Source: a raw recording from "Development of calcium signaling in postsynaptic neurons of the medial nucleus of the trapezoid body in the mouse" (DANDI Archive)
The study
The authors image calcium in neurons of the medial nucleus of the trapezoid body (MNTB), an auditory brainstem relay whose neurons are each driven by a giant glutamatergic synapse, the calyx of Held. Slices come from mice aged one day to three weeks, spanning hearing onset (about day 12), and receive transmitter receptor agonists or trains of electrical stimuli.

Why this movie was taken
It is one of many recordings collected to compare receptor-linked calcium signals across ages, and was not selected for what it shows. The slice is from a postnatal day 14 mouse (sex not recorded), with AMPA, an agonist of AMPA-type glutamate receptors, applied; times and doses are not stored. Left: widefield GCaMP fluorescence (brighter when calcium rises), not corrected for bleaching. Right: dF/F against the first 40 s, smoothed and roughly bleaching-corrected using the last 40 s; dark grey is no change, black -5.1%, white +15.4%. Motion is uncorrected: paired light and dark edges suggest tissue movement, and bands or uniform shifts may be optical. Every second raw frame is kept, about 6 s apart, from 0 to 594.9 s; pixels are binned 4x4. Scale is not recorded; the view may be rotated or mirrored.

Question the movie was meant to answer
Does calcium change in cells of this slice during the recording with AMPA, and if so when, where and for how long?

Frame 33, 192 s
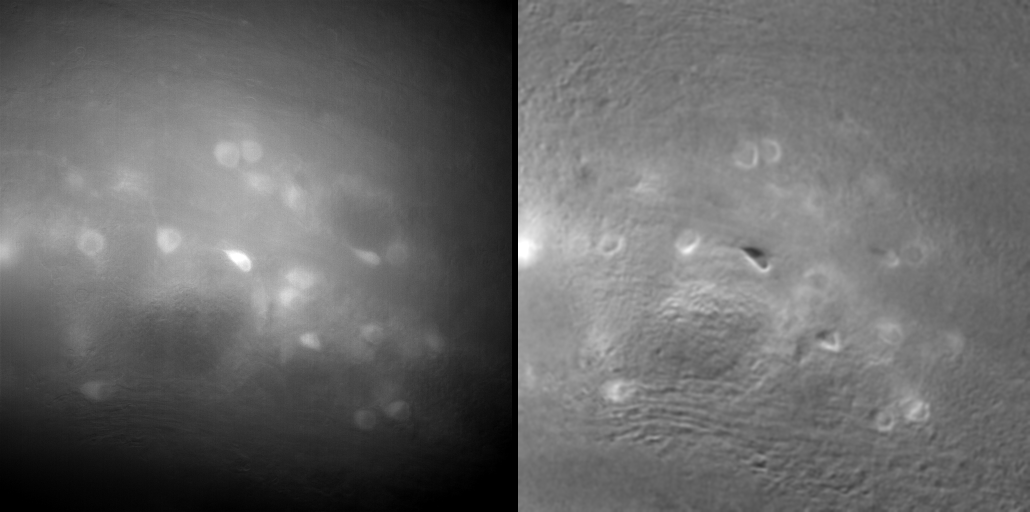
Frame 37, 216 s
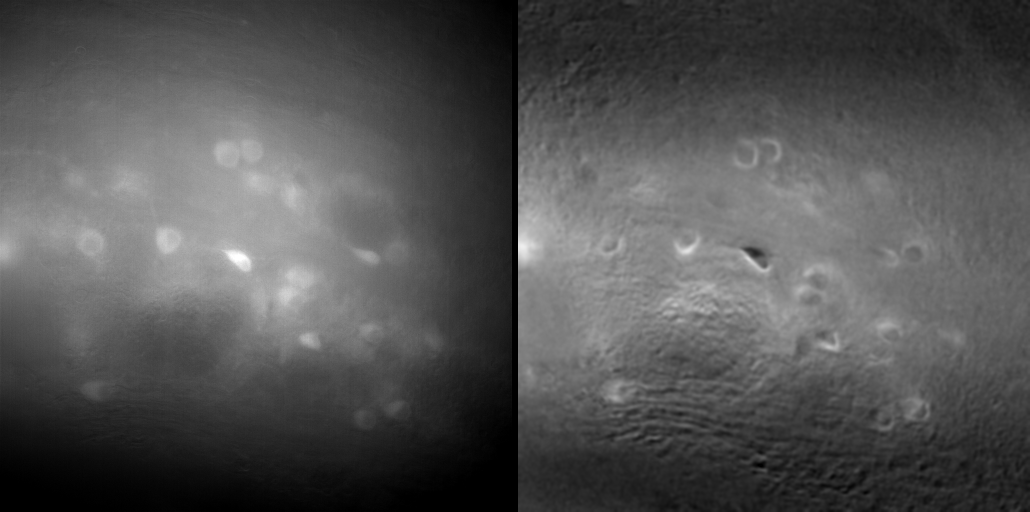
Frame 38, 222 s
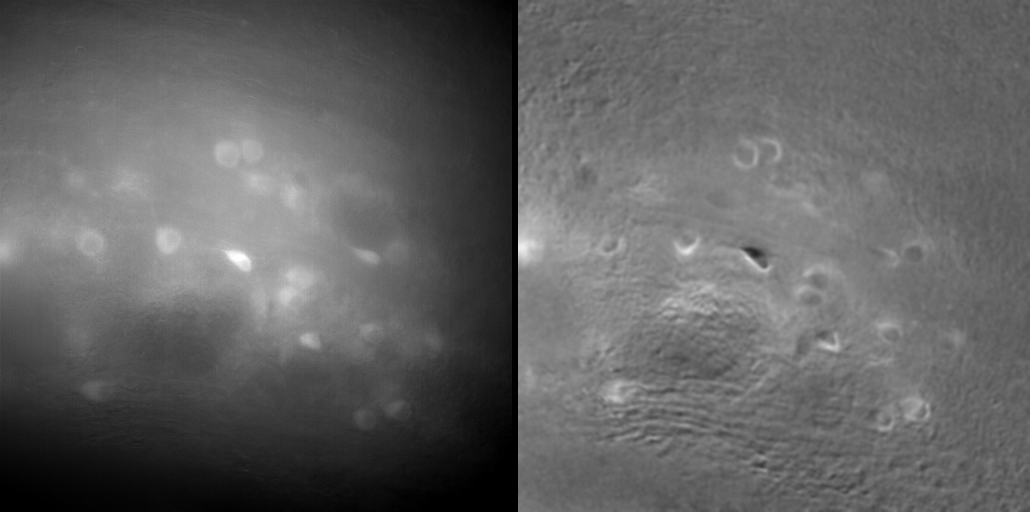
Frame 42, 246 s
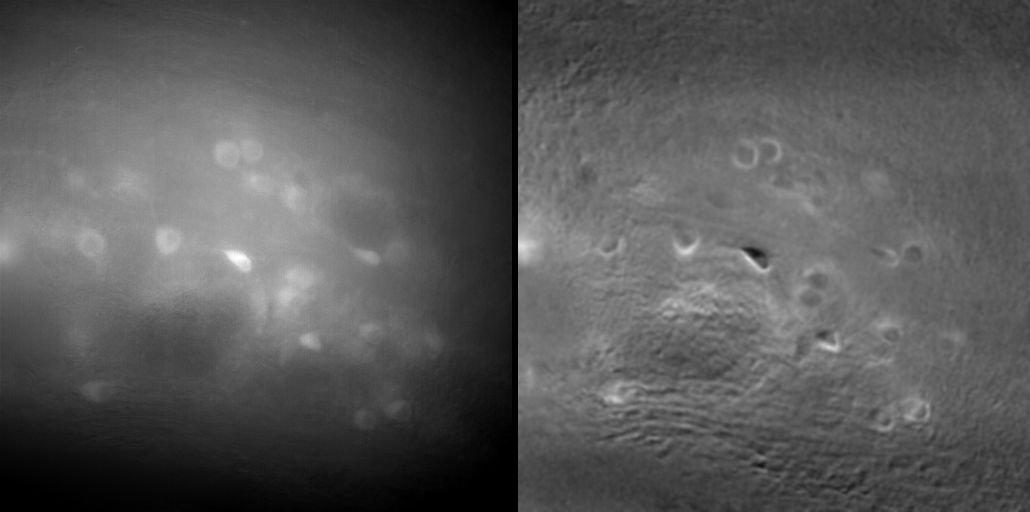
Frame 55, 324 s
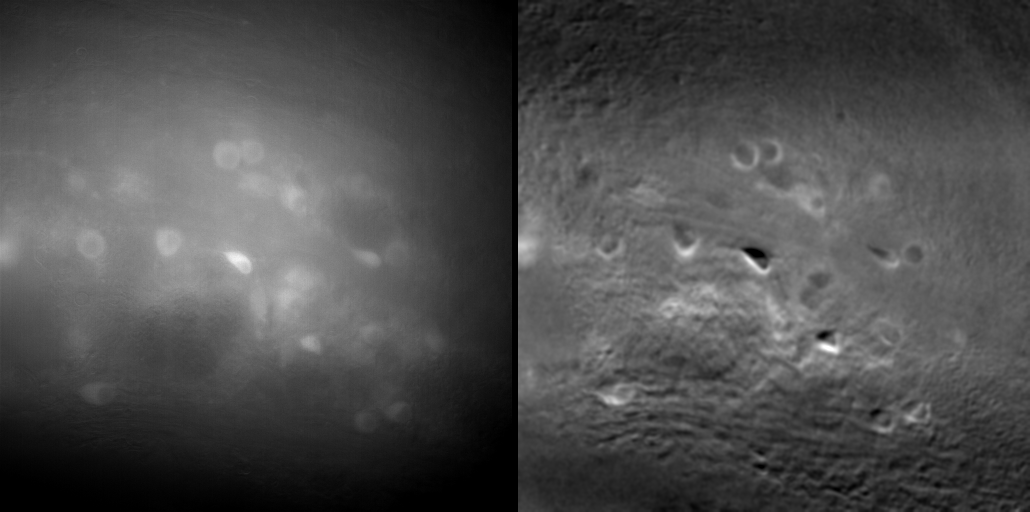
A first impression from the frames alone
Somata swell as calcium falls and do not visibly recover. Seen: whole-soma signals at 162-168 s turn into thin rims around fading interiors by 186-222 s. Earlier measurements in the notes put radius 8-10% above rest by 192 s and 11-24% by 246 s. The rims look sharp at first, and some go all the way round, which displacement alone would not give. Known: excitatory agonists can swell neurons through sodium entry followed by chloride and water. Inference: the osmotic load outlasts the calcium signal, so a calcium readout alone would call these cells recovered while they are still swollen. Later focus drift limits sizes after about 250 s.

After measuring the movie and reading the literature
Neurons swell during one AMPA recording
In one mouse brainstem slice recorded with an AMPA-type glutamate agonist, all seven neurons that could be outlined became 8-23% wider within about 80 seconds of a calcium surge and stayed wide for as long as the focus allowed measuring, but none of the other testable AMPA slices showed it.

What could not be done comes first. There is no z-stack, volume dye, vehicle or receptor-blocker movie, so neither cell volume nor the role of AMPA is tested. Repeating the measurement in other slices went against a general effect: 0 of 4 other AMPA movies show it. One P14 slice kept its cell sizes once focus returned, P7 cells measured smaller in 8 of 8, P21 cells hardly changed before drifting, and one P14 movie lost focus. In the NMDA movie from the same subject 4 of 6 cells enlarged, one did not and one shrank.

What is seen in this slice is consistent. Seven of seven MNTB somata with usable outlines enlarge. They are steady for about 165 s, calcium peaks at frames 28-29, and then median radius rises to +9% at 192 s and about +13-14% by 246 s, range 8-23%. Two more cells agree, and the gap in the close pair narrows. Outward movement on all four sides, after drift is removed, holds in 4 of 7.

Could the imaging have made this? The dF/F panel alone could: its rims mix motion, brightness and baseline division. The outlines came from the raw panel, where this does not apply; 4x4 binning and keeping every second frame cannot enlarge cells. Comparable blur moves outlines only a few percent either way, and the field is not magnified. A widefield movie is, however, a single plane, and axial movement as the tissue responds remains the main rival, about 20%. By frame 55 four of the seven cells have edges at 0.71-0.81 of rest; by frame 98 some measured radii have fallen again in poor focus. 'Do not recover' is therefore supported only for the first two to three minutes.

The calcium half of the claim is also qualified. Core brightness is back to 0.85-1.02 of rest at frame 42, while fluorescence in a large aperture is still 1.05-1.27, above rest in 7 of 7. Blur does not create this split. Indicator dilution would, but so might a plane change, and the split follows swelling only loosely across cells. Whole-cell fluorescence did fall from its peak, so calcium probably declined, though perhaps less than a mean trace suggests.

Agonist-evoked neuronal swelling is known: the nearest opened paper, PMC8536653, describes it for NMDA and domoic acid in slices. The passages read in the source paper do not mention cell size. What remains new is one candidate MNTB example and a caution for reading calcium decay. Sodium, chloride and water entry is established elsewhere for other triggers and untested here.

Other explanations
1. Axial movement or tilt bringing wider cross-sections into focus: about 20% as main cause, not excluded. For: late drift of about 6 px and defocus; the slice may itself move when tissue swells; residual non-rigid motion 1.4 px at frame 42; not all four sides move out in 3/7 cells. Against: 7/7 same sign, onset after calcium, edges held.
2. Defocus or halo: under 5% up to frame 42 (blur control has both signs; aperture/core ratio unaffected by blur); important later.
3. Brightening shifting the edge: under 3%; at the brightness peak, frame 29, radius changed -3.1 to +2.9%, then grew while cells dimmed.
4. Spreading-depolarization-like event as trigger, within the swelling account: about 10-15%. For: near-synchronous rise, haze included. Against: half-rise at frames 27-28 in all 42 blocks, no wave resolved at 6 s; a review says brainstem undergoes it weakly.
5. Osmotic or perfusion change independent of AMPA: about 5%; needs vehicle.

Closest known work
Nearest: PMC8536653 (passages opened), a review: NMDA and domoic acid swell neurons in slices without spreading depolarization; SLC26A11 blockers reduce NMDA and veratridine swelling; ouabain soma swelling persists 40 min. Same phenomenon; differs in cell type, agonist and lack of GCaMP. What is left as new is only a candidate example in MNTB neurons in an AMPA recording, with its timing against GCaMP.
PMC11423184 (opened): chloride-dependent veratridine swelling of cortical neurons in slices by cross-section area; different trigger, with AMPA and NMDA receptors blocked.
PMC4916329 (opened): axonal swelling after spike trains; distant.
PMC3758302 (abstract only): cortical neurons under excitotoxic agonists.
Rungta 2015 Cell: cited in a check, not read. My 10 searches found no MNTB case.

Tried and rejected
- Large elongated cell (saturated; outline follows its core), tri2 and the smaller elongated cell's outline (core only) and two blurred mid-field cells (midU to +61%, mid1) were left out of the count of 7; all were positive but unreliable.
- Ring-cell nucleus: 6.2 px at first, 6.0 before the response, 6.4 at frame 42, 6.8 at 55, 5.5 at 97; too small to use.
- Integral inside the growing outline (1.31 at frame 42) replaced by the tracked large aperture (1.17).
- Heavy blur moves radius -15 to +14%, so late sizes, including the 36% maximum in the round cell, are not relied on.
- Both display-gamma readings tested; v^(1/1.2) matches the right panel (slope 1.02).
- Cell-by-cell link between swelling and dilution index: weak, n=7.

